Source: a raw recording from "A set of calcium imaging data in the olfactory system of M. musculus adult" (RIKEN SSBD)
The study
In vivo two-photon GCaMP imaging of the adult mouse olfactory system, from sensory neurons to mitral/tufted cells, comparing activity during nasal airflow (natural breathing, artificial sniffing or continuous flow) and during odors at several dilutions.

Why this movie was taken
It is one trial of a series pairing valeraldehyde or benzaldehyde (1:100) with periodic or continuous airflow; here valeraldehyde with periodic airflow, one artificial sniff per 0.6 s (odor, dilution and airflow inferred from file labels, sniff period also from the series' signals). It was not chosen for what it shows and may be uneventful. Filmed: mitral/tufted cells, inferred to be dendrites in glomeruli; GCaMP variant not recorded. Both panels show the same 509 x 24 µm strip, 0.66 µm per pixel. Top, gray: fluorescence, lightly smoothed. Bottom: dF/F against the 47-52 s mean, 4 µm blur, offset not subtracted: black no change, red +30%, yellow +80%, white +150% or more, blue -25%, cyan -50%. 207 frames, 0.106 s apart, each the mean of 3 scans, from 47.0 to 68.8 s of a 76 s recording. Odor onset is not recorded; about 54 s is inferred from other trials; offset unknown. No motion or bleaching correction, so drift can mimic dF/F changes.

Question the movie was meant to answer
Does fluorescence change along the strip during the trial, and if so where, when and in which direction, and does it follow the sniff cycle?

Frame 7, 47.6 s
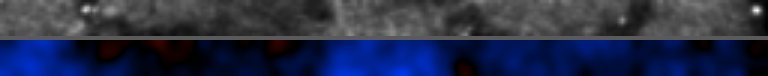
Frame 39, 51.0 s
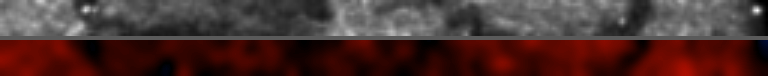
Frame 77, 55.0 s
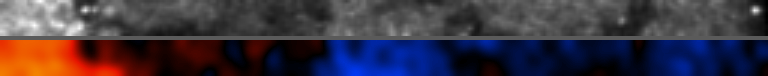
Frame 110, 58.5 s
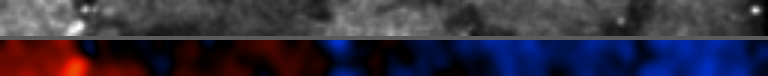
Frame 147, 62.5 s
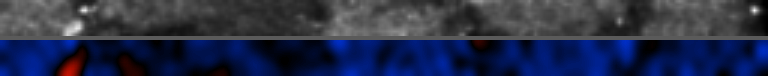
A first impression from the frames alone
Odor response goes from focal to strip-wide and back to focal over a few sniffs. On the first odor sniff (55.0 s) only the far-end tufts surge, while mid-strip stays about 15% below its mean. One sniff later (55.7 s) every patch rises, far-end to about 97% and the others to 30-44%. The strip-wide part fades by about 57 s, while the far-end surges continue to 60.5 s. The dark gaps and bright puncta rise much less than the neuropil, which argues against a uniform illumination or focus change. Rising odor concentration could recruit weakly tuned receptors until adaptation or delayed inhibition removes the broad part; a brief arousal or neuromodulatory gain change is an alternative. The one-sniff delay of the broad component is the unusual feature. These causes are inferred.

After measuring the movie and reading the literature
Odor response reaches some glomeruli late, then fades
When valeraldehyde arrives, the glomeruli at one end of the strip brighten at once while the middle and far ones rise 0.2 to 0.7 seconds later and most of the broad rise then fades; this was seen in three of three valeraldehyde trials of one strip, but the cause was not tested.

Cause was not tested: no odor or flow trace comes with these files. What follows is one strip, six trials.

The glomeruli already follow each 0.6 s puff before odor. The first reader saw valeraldehyde light one end alone, then the whole strip, then one end again. The pixels support a gentler version. The far-left glomerulus starts first and P2a follows about a frame later, reaching +51% within the same first sniff. The still at 55.0 s caught only the start of that sniff. Middle and right patches rise later, and by about 59 s they peak at or below pre-odor level while the left one reaches 66-76% and P2a stays modestly raised.

The lateness repeats. C's half-rise trails the left glomerulus by 0.72 and 0.64 s in the two periodic valeraldehyde trials and 0.27 s under continuous flow, against 0.07-0.10 s in three benzaldehyde trials. The delay is therefore odor-dependent, but not a fixed sniff. Which patch is last depends on the measure, so I claim only that C and R2 are late.

One detail stands out, and it is broader than I first reported. C's usual airflow peak is missing on the first odor sniff in 4 of 4 periodic trials, with both odors, and in 0 of 48 pre-odor sniffs. It is thus not a valeraldehyde effect. A flow loss at valve switching, inhibition or a phase shift could each produce it. Dips before the odor rise in continuous-flow and benzaldehyde trials favour a flow loss; the lack of a comparable new loss at odor end counts against it.

Movement is small but real: about 1 um at onset, and the left punctum brightens. Depth shifts cannot be measured. Opposite changes in neighbouring wide patches and an unchanged gap-to-neuropil slope make an artefact unlikely. Averaging three scans per frame leaves the 0.03-0.08 s lead of L over P2a unresolved, but cannot create the longer delays. Values below baseline late in odor may include drift, since gaps are also low by 61.8 s.

The best account is ordinary: strongly driven glomeruli respond first, weaker ones later, then they adapt. Moran et al. report this class, with the most sensitive glomerulus adapting while others facilitate. What is left as new is only the lost airflow peak in one glomerulus. The likely source, Iwata et al. 2017, could not be opened, and its Figure 8 may show these trials.

A blank valve switch, a photoionization trace and a dilution series would decide between the causes.

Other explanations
1. Airflow disturbance when the odor valve switches, as contributor to the missing peak: about 30%. For: 4 of 4 periodic trials with both odors lose C's peak; in benzaldehyde L and R1 dip too, and continuous-flow patches dip before L rises (-3 to -9 SD). Against: in valeraldehyde L and P2a have no dip, and at odor end there is no comparable new loss of C's peak, though decaying odor calcium could hide one.
2. Early inhibition by other glomeruli, as contributor: about 35%. For: L rises while C drops by up to 14 SD; a preprint reports such suppression. Against: dips in continuous-flow trials begin before L rises, so a source would lie outside the strip.
3. Odor-induced phase shift of the airflow rhythm, as contributor: about 35%. For: in benzaldehyde C's rhythm is about reversed in 2 of 2 trials (197 to 17 and 153 to 335 degrees, late-odor phase 5 and 300); R2 shifts about 55-70 degrees in 2 of 2 valeraldehyde trials. Against: C's amplitude is then only 2-5% in valeraldehyde, so its phase there is weak evidence.
4. Arousal or gain change: about 5%. Against: timing repeats across trials and patches start separately. No arousal measure, so not tested.
5. Movement or focus: about 5%. For: shift of about 1 um at onset, left punctum brighter, depth unknown. Against: patches are tens of um wide, L and C change in opposite directions together, gap slope unchanged.
Contributors can coexist.

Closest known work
Nearest opened: PMC8059884, Moran et al. 2021, glutamate and calcium signals of mitral/tufted glomeruli. Same: glomeruli of one field adapt, facilitate or are suppressed over successive inhalations; at high concentration the most sensitive adapts while others facilitate. Left as new: only a glomerulus losing its airflow peak on the first odor sniff before rising, which I did not find in the passages read.
PMC12236928 (opened): preprint; mitral/tufted cells of early glomeruli excited, those of later-activated ones suppressed. Differs: within one sniff, tens of ms.
PMC4672005 (opened): responses change abruptly after the first sniff, resembling lower concentration. Differs: spikes in awake mice; no recruitment.
PMC3610170 (opened): focal plus diffuse responses in anesthetized mice. Differs: spatial decay, not patch-by-patch delay.
PMC13116878 (opened): cites airflow responses in about half of glomeruli; not about odor onset.
PMC6597857 (abstract only): inhalation-linked timing by cell type.
Iwata 2017 (not available): likely source.

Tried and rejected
One strip-wide event: rejected, patches rise at different times. Fixed one-sniff delay: rejected as general (0.27 s in 140, 0.07-0.10 s in benzaldehyde). Missing peak as valeraldehyde-specific: rejected, 4 of 4 periodic trials of both odors. 'C always last': dropped, R2 ties or is later in some measures. Spread from L with distance: weakened by C, not excluded. Sideways drift: too small; depth movement not measurable. Arousal: disfavoured, not tested. Inhibition from L alone: weakened, continuous-flow dips precede L. Projection and averaging: frames are means of 3 scans, so L-P2a differences of 0.03-0.08 s are unresolved; the 4 um blur cannot join patches this wide; the 47-52 s baseline averages over sniffs, so values below zero at a trough are ordinary. The excerpt omits 0-47 s and the last 7 s. Cut outputs (a check shifts, a check correlations, a check drift means) are not used.

